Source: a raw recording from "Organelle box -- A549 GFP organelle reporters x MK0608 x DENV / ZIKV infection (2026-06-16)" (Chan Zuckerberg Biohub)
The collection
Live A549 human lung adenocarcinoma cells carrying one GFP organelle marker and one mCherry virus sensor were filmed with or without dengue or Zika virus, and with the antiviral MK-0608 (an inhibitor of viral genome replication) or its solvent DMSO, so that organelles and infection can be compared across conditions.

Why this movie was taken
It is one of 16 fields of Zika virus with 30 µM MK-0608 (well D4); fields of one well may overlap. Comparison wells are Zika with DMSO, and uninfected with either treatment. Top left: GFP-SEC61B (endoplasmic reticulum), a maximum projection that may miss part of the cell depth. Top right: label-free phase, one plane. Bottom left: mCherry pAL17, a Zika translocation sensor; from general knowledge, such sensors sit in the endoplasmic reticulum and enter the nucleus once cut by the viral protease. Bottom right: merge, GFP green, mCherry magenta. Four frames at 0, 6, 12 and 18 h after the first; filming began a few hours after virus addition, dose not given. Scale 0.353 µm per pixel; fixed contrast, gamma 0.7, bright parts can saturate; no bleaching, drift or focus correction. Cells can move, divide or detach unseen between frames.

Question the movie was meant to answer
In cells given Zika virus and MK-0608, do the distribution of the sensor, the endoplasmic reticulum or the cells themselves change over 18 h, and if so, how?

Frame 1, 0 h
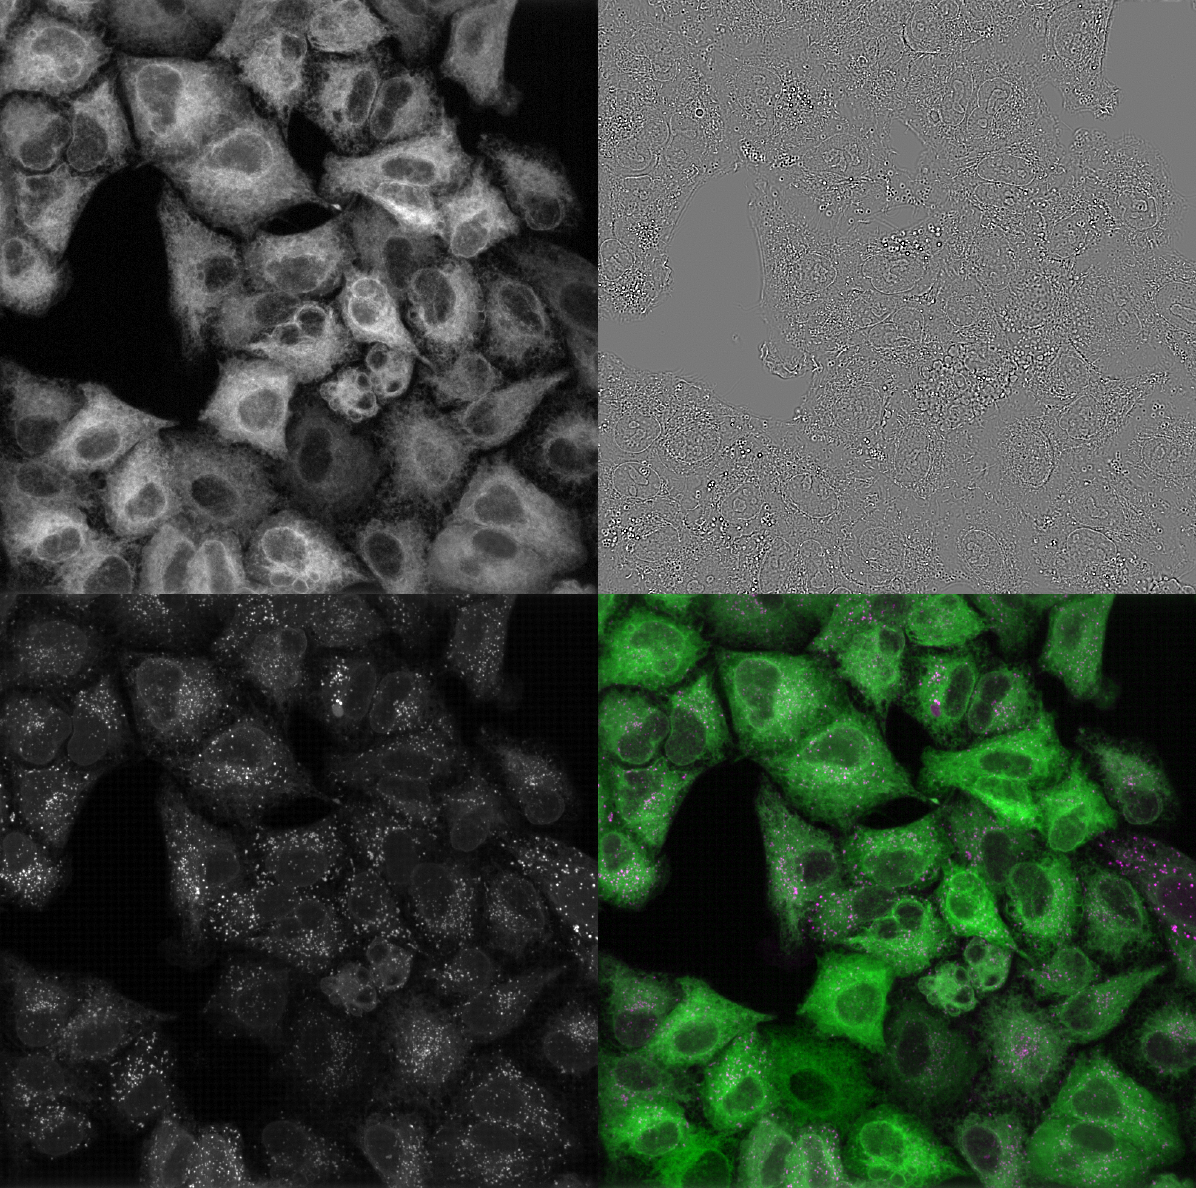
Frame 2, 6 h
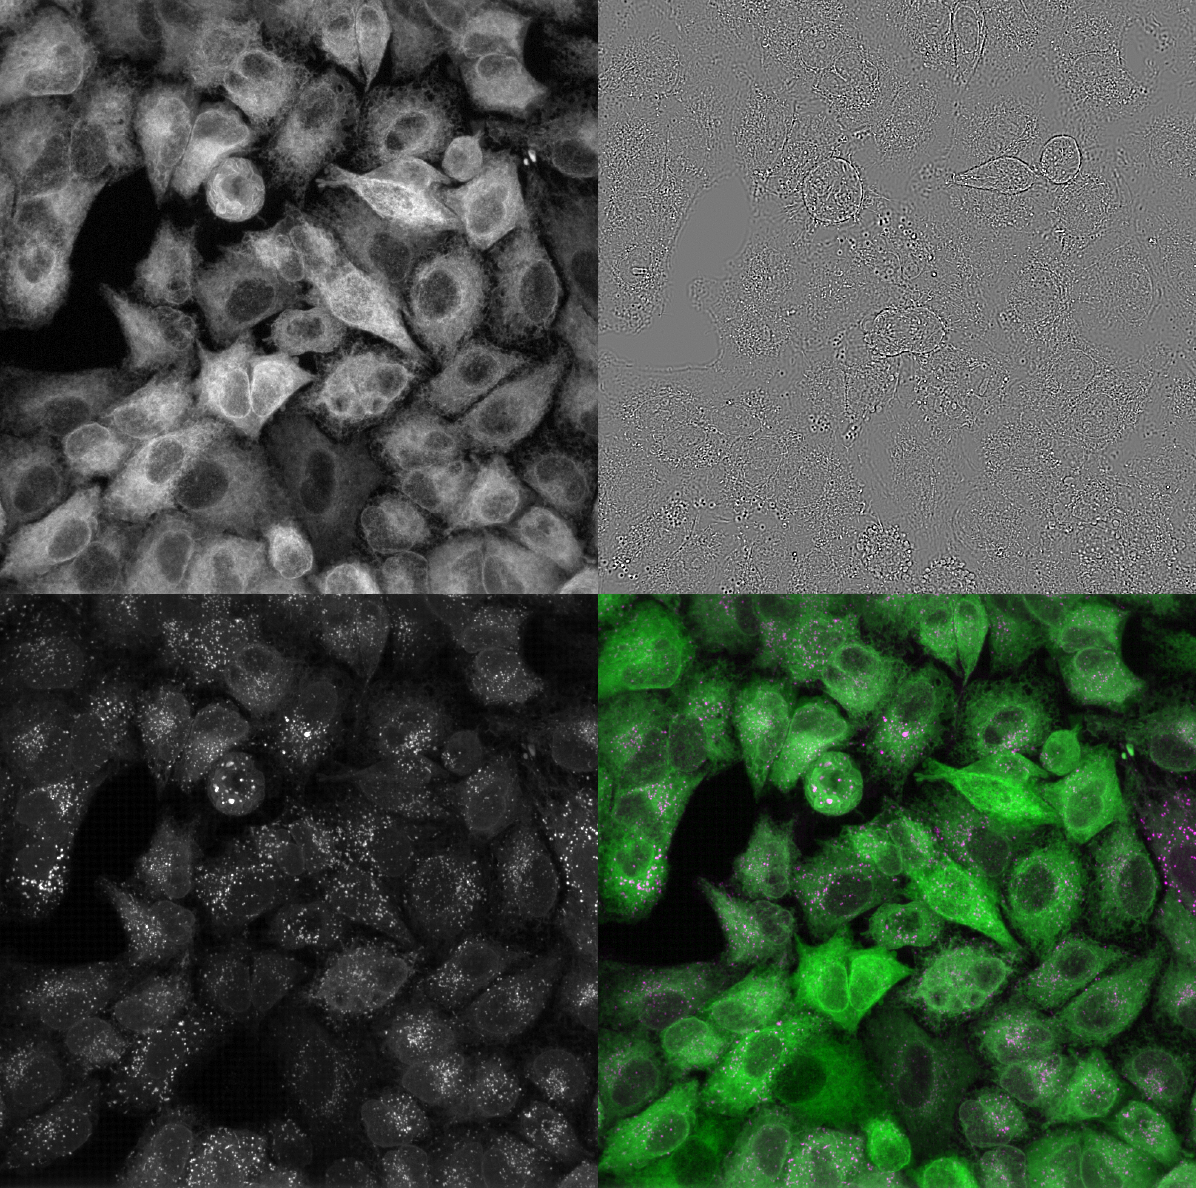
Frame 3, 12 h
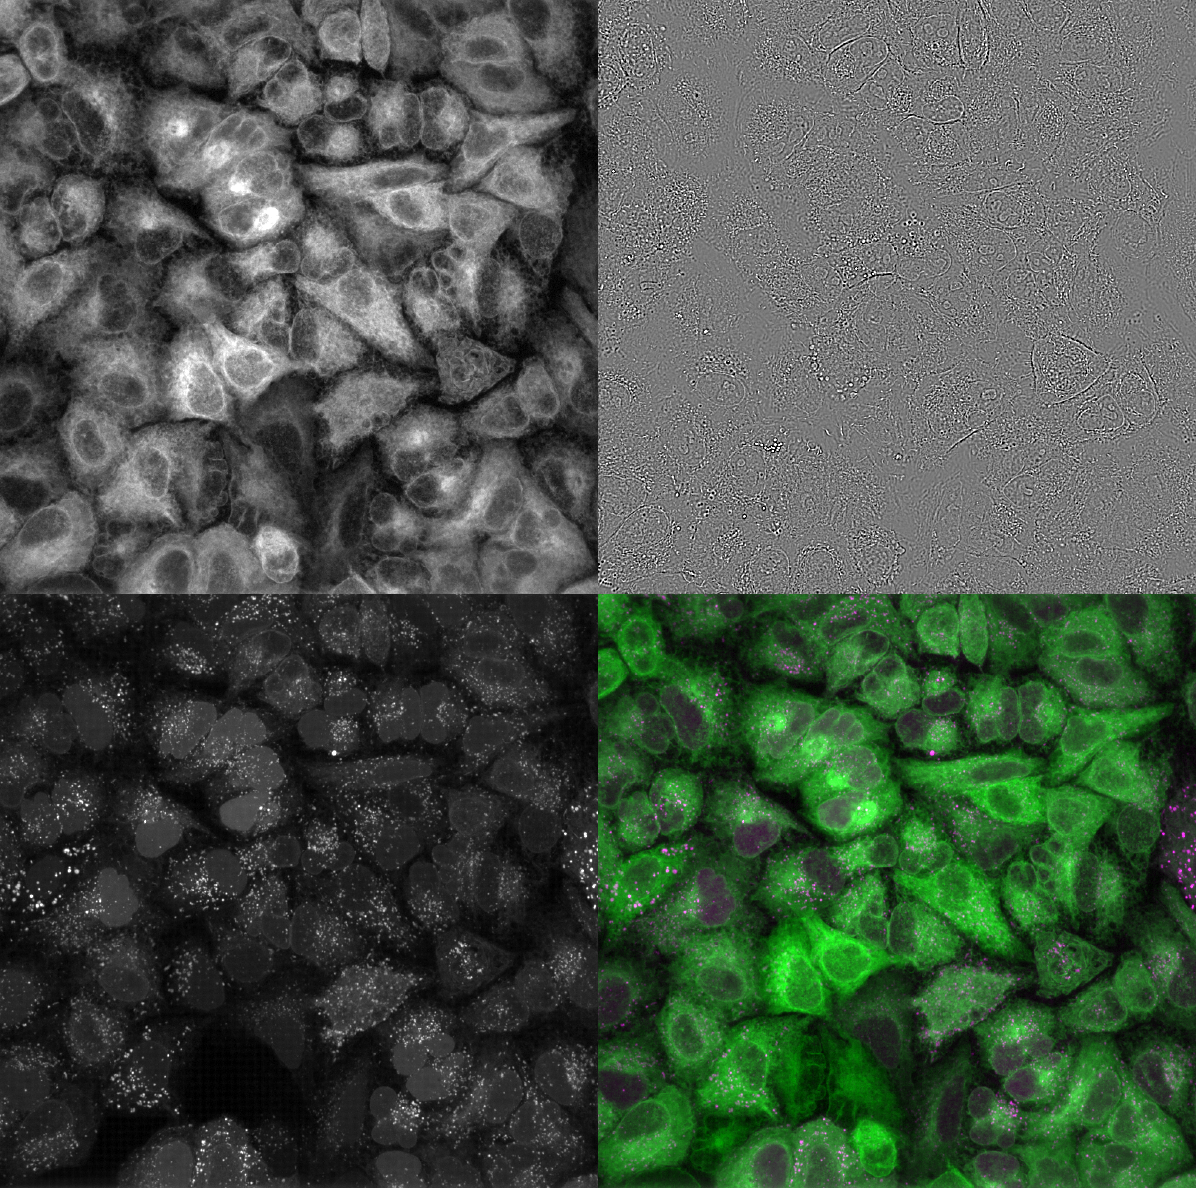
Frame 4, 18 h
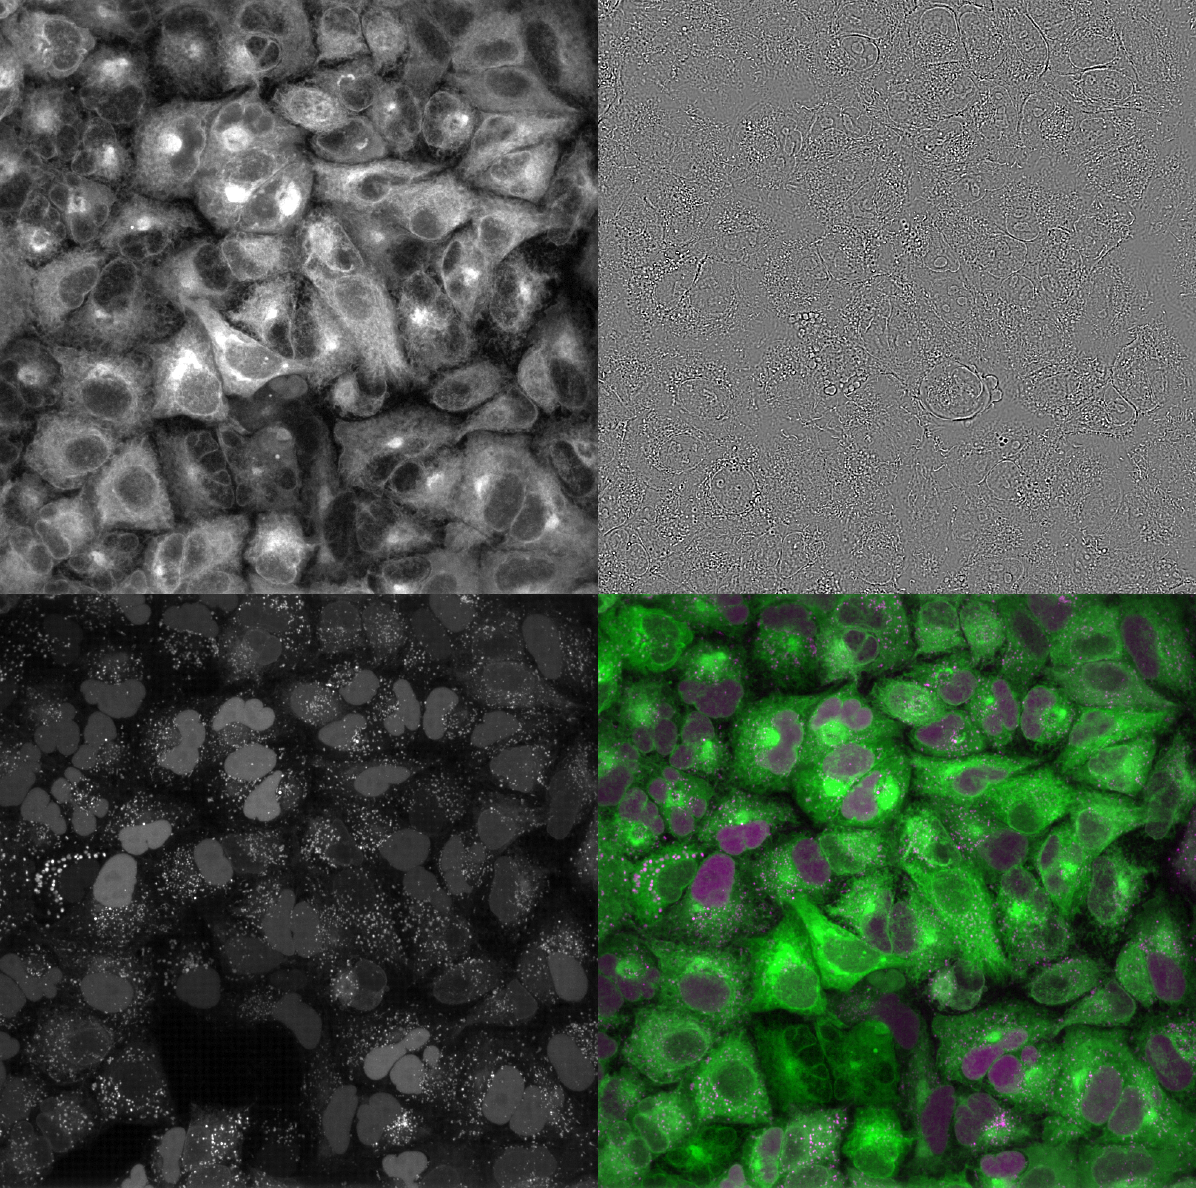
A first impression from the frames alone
Cumulative sensor cleavage and ER condensation are uncoupled between cells. The brightest nuclei lie in cells with no ER mass comparable to those in the cluster, whereas the cluster has the strongest masses but less bright nuclei. Nuclear mCherry integrates cleavage and depends on sensor supply, while ER masses report remodelling. High sensor, low SEC61B expression or different infection ages could explain the mismatch. A drug-specific possibility is that protein output and replication-site growth separate when RNA synthesis is partly blocked. That last reading is speculative, and one endpoint cannot distinguish it.

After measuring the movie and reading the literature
Viral sensor and ER clumps only loosely track
In Zika-infected cells, a nucleus brighter with cut virus sensor tends to go with a stronger clump of endoplasmic reticulum by 18 hours, but only loosely, with or without the antiviral drug, and the two cells that seemed to break the link do not show it once their dimmer ER label is allowed for.

First, what came out against my own reading or could not be run. If unequal marker supply caused the mismatch throughout the field, correcting for it should tighten the link between nuclear sensor and ER mass. It did not: in D4 at 18 h the correlation was 0.48 raw, 0.42 after allowing for SEC61B and non-nuclear sensor, and 0.24 as a ratio (127 cells). NS3 and dsRNA stains, the stack and earlier tracking were unavailable.

The observation itself is half right. The left pair and the cluster have similar nuclear sensor: 0.25 and 0.28 against 0.21, 0.27, 0.25 and 0.29; only 1 of 4 cluster nuclei is clearly dimmer. The cluster probably looked dim because GFP haze whitens its magenta in the merge (inference). Bleed-through is excluded. Both left cells do have smaller, dimmer ER masses than all four cluster cells. They also carry 2-3 times less SEC61B, and peak ER relative to local ER is 4.6-4.9 against 2.4-2.9, with saturation making two cluster values lower bounds. This pair therefore does not demonstrate that cleavage and condensation are separate processes.

Across cells the two are not uncoupled. At 18 h, relative ER peak and nuclear sensor correlate at 0.24 in drug (127 cells, 3 fields) and 0.39 in vehicle (97 cells, 2 fields). Vehicle at 12 h, with similar nuclear signal, gives 0.25 (95 cells). Fraction against fraction gives 0.22, 0.42 and 0.38. Raw signals give 0.48, 0.34 and 0.00: there the drug cells are more coupled. At 12 h drug cells show no coupling (-0.16). The measures disagree on any drug difference, there is one well per condition, and fields may overlap.

A visible extreme case occurs without drug: two neighbouring sensor-free cells in C4_3 have bright ER masses. It shows that missing sensor can separate the readouts; it does not show that this is the usual cause. One uninfected cell also had a bright ER body.

Projection, gamma and saturation matter. GFP is a maximum projection that may miss depth, a thick cluster may look stronger, and strong masses are clipped; either could produce part of the raw contrast. Four time points prevent dating infection.

The record has no paper. The nearest opened paper, PMC9640912, reports a strong positive correlation of the same two kinds of signal over time in dengue. Zika's ER concentration is established. What is left is a looser relation between cells with separate reporters, in Zika, with and without MK-0608. A drug-specific separation is not supported.

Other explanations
1. Merge impression: GFP haze over left nuclei is low (0.07-0.14) and over cluster nuclei high (0.18-0.26), so left nuclei look purer magenta. For: the mCherry values themselves are similar. Bleed-through excluded: sensor-free GFP-positive cells read 0.003-0.006 in mCherry. About 80% as the reason the cluster looked dimmer; inferred.
2. Thickness and projection: a compact cluster gives brighter projected ER and haze. About 50% as contributor; needs the stack. Left 2-D ratios cannot exclude it.
3. Infection age: both groups had similar nuclear signal at 12 and 18 h, so weak for this pair; plausible for the field-wide scatter (about 50% as contributor), untested because onset was not tracked.
4. Drug separates protein output from replication-site growth: about 5%. For: relative coupling is absent in D4 at 12 h (-0.16 [-0.37, 0.05]) while C4 at 12 h has 0.25; fraction coupling is somewhat lower in D4 18 h (difference from C4 18 h 0.20 [-0.03, 0.44]). Against: no such difference against C4 12 h at similar nuclear signal (0.01 [-0.23, 0.24]); raw coupling is stronger in D4 18 h than in C4 12 h (C4 minus D4 -0.47 [-0.73, -0.22]); 6 h vehicle cells also show none (0.12 [-0.18, 0.40]). One well each.

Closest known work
Nearest: PMC9640912 (opened at passages). Same: ER-anchored NLS reporter cut by a flavivirus protease, filmed with an ER signal; reports strong positive correlation of nuclear reporter with perinuclear ER intensity (14 dengue-infected cells; Fig. 8B by caption). Differs: dengue, no drug, both proteins from one construct, correlation over time rather than between cells at one time. Left as new: only the looser between-cell relation with separately supplied reporters in Zika, with and without MK-0608.
PMC10754076 (opened at passages): Zika concentrates ER in perinuclear main replication compartments; bortezomib impairs polyprotein processing and their formation. No protease sensor.
PMC7708840 (opened at passages): dense central ER, Sec61beta-GFP, overlapping dsRNA in Zika-infected U87 cells.
PMC4862633 (opened at passages): 7DMA (MK-0608) loses potency when added after about 10 h; no ER readout.
PMC5826272 (search abstract only): extreme cell-to-cell variation in dengue and Zika RNA.
PMC7039541: not openable.

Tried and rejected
- Supply as cause of the field-wide scatter: tested by normalising and partial correlation; came out against.
- GFP bleed-through: rejected.
- Saturation: affects cluster masses C and D, not nuclei.
- Ring size: peak/median ranks agree between 30 and 45 px rings (0.96-0.98); this tests ring choice only, not segmentation accuracy.
- "Brightest nuclei have weak ER" as a rule: share of top nuclei below the field median was 2/4, 2/5, 1/5 in D4 and 0/5, 2/5 in C4 at 18 h, so not a rule.
- Small sensor-free regions found automatically were not counted as cells, since an ER mass can itself exclude sensor.
- Patch "right big" in a check missed its nucleus and was not used. Nuclear signal vs total mCherry is partly circular and not used as evidence.

